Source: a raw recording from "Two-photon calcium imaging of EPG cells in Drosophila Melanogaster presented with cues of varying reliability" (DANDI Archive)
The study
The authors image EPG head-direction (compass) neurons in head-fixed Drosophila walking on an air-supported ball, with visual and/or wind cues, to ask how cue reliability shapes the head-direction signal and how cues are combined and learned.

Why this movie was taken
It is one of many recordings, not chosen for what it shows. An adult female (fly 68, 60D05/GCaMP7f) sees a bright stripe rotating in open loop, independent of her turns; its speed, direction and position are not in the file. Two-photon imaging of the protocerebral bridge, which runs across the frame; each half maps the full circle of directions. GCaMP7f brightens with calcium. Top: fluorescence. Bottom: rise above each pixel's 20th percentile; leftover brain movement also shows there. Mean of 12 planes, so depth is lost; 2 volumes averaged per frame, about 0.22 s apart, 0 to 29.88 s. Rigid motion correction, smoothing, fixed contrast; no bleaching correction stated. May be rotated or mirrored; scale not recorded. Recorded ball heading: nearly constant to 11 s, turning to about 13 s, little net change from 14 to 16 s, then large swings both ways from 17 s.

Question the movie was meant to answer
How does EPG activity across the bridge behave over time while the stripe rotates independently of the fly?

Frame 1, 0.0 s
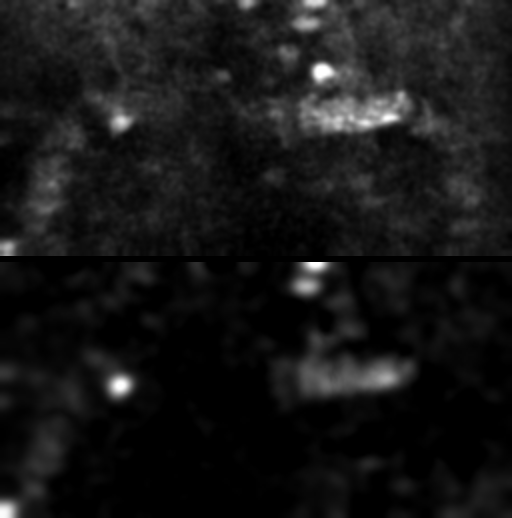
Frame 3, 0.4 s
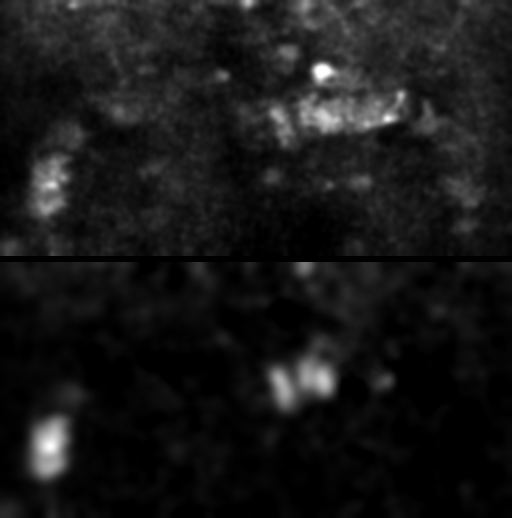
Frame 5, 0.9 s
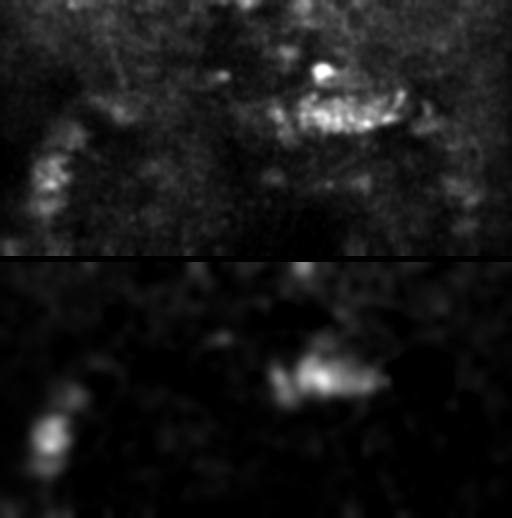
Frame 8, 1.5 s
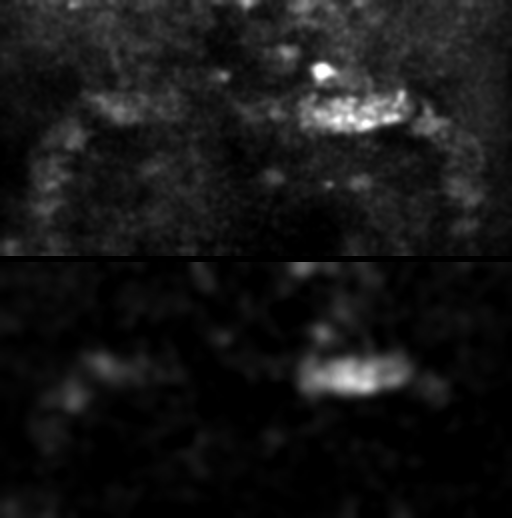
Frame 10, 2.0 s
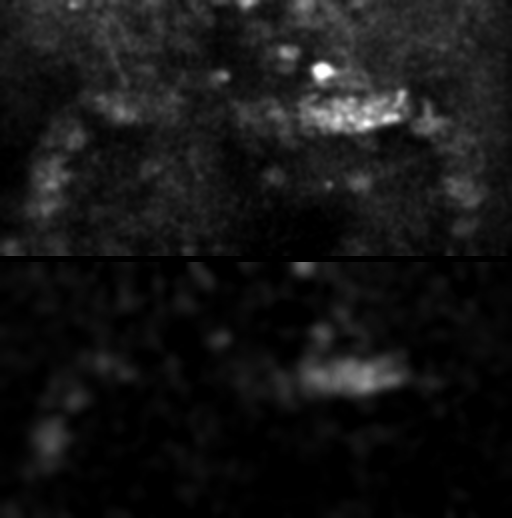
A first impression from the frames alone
Each glomerulus keeps its place in the 1.9 s cycle although the bump reaches it by different routes. Seen: in the kymograph the same outer-medial glomerulus lights up about every 1.9 s from start to end. The beat keeps its timing before 8.5 s, when this site is the forward limit of a short swing. It also keeps it from 9 to 15 s, when the site is the rear limit of a swing across the wrap point, and during the full circuits. The beat resumes on schedule after the faint cycle near 13 s. Established: a ring attractor can move its bump either way between two sites. Inference: an external periodic drive fixes where the bump is at a given phase, while the network chooses the direction of travel. A two-site alternation would fit as well as a rotating stripe.

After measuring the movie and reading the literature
Compass cells keep a spinning stripe's beat
In one recording, while a stripe spun around a fly too fast for her compass to follow fully, the groups of compass cells kept nearly the same timing within a 1.9-second beat, even though the patch of activity swung over different arcs and only sometimes went all the way round.

The tests that would settle the cause could not be run: there is no stripe log, no darkness movie and no second recording at this speed. What follows rests mainly on one fly and 15 cycles.

Compass (EPG) neurons hold a bump of activity that normally follows a landmark. Here a stripe turned independently of the fly and the bump mostly failed to go round with it. Timing nevertheless held. The bridge beat at 1.90 s throughout. Between the early, middle and late epochs, 8/8, 8/8 and 7/8 ring bins kept their preferred phase within 30 degrees, six of eight firmly bounded within 45. Either bridge half alone gives the same answer. A waveform learned in other epochs predicted left-out cycles as well as the epoch's own. One bin, part of the named site, did move: it led by 16-22 degrees, about 0.1 s, in the middle epoch. So timing is kept to roughly half a frame, not exactly.

The routes differ. Winding was about zero in four of four early cycles, +0.80 turn in the next, about zero in three on another arc, then variable; only two of seven late cycles made a full turn.

The clock is probably the stripe: four of five open-loop movies have dominant periods near nominal stripe speeds, and the beat is absent from control tissue and the closed-loop movie. This remains an inference.

The first reader's claim that the drive fixes where the bump is was not supported. At the same cycle moment the bump averaged 159, 273 and 216 degrees in the three epochs. Many glomeruli share one of two nearly opposite phases, so the bump can cross either border and stay on time. Strict two-state switching was rejected in three of three epochs, but a bump sliding between two driven sites was not. A plain sensory response with changing gain describes timing equally well, so network choice is untested. Simple uniform attraction is disfavoured because it predicts drift that is not seen.

Repetition is limited. One of five other movies, a second fly at 94 deg/s, changed arc with a 6-degree common shift, but only 4-6 of 8 bins stayed within 30 degrees and one epoch had two cycles. A third fly offered no clean route change.

The nearest opened paper (PMC5306390) covers capture, sliding, jumping and following a rotating bar. What remains as new is persistent glomerular timing across changing arcs. The source paper's Extended Data Fig. 7 and three central earlier papers could not be read, so priority is not established.

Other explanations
1. Two-site or hemifield drive (uneven map). Phases cluster near 80-165 and 275-320 deg in the main movie. Strict simultaneous two-state switching is rejected in 3/3 main-movie epochs (minor/major axis 0.36, 0.48, 0.25 against null 95th percentiles 0.14, 0.02, 0.18; p=0.002, the floor of 500 draws, with a crude rolled-residual null). A bump sliding between two driven sites would also fail that test, so two-site input is still open; about 40% as the form of the drive and compatible with the best explanation.

2. Uniform attraction with phase slip. Noise-free simulation predicts 0.23-0.52 turns of drift in four cycles for 45-97 deg swings; about none is seen with 72-82 deg. Only this simple form is disfavoured; about 10%.

3. Fixed sensory modulation with epoch-specific gain and baseline, without route choice. The shared-waveform fit is exactly this and describes timing equally well. Not excluded; about 30%, overlapping rival 1.

4. Internal or turning rhythm: heading nearly constant to 11 s and periods follow nominal speeds; below 5% without the log.

5. Motion, projection or display artefact: below 3%. Beat absent from control tissue, but the small registration shift is beat-locked, probably pulled by the bright bridge.

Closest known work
Nearest opened: PMC5306390 (passages), a spiking bridge model that also summarises Seelig and Jayaraman 2015: the bump slides or jumps to a cue, follows a rotating bar and switches between two competitors. Same: cue capture, sliding, jumping. What is left as new: under a fast rotating stripe, timing per glomerulus persists while the arc and winding change.

PMC12321575 (opened, passages): source of these data; variable following of cue shifts; this timing result not in the passages retrieved.

PMC12724720 (opened, one passage): closed-loop stripe and dark sessions; octopamine and plasticity of visual anchoring.

PMC5328262 and PMC11365315 (opened, search terms not matched): models of landmark/motion and multi-cue integration according to their abstracts.

PMC10060160 (not opened): by abstract, mammalian head-direction anchoring and drift.

PMC4704792, PMC8115876 and PMC7753972 were tried from memory and not readable, so 'not described in print' is not established.

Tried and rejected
First ring-phase calculation failed on an empty left-half bin; fixed by averaging the available half. Uniform attraction predicts too much drift. Time-shifted waveform as negative control fits badly; opposite-phase fits were set to zero by construction, so the near-zero values at large shifts are partly imposed. Strict two-state switching rejected.

Processing: planes are averaged and two volumes merged per frame (0.22 s), so slides and jumps in fast returns cannot be separated, and calcium-indicator decay delays peaks. A constant delay cannot create agreement between epochs. Averaging bridge halves did not create it, since each half gives it alone. Epoch borders were taken from the first reader and the kymograph, not chosen blind; 30 s gives only about 4, 4 and 7 cycles.

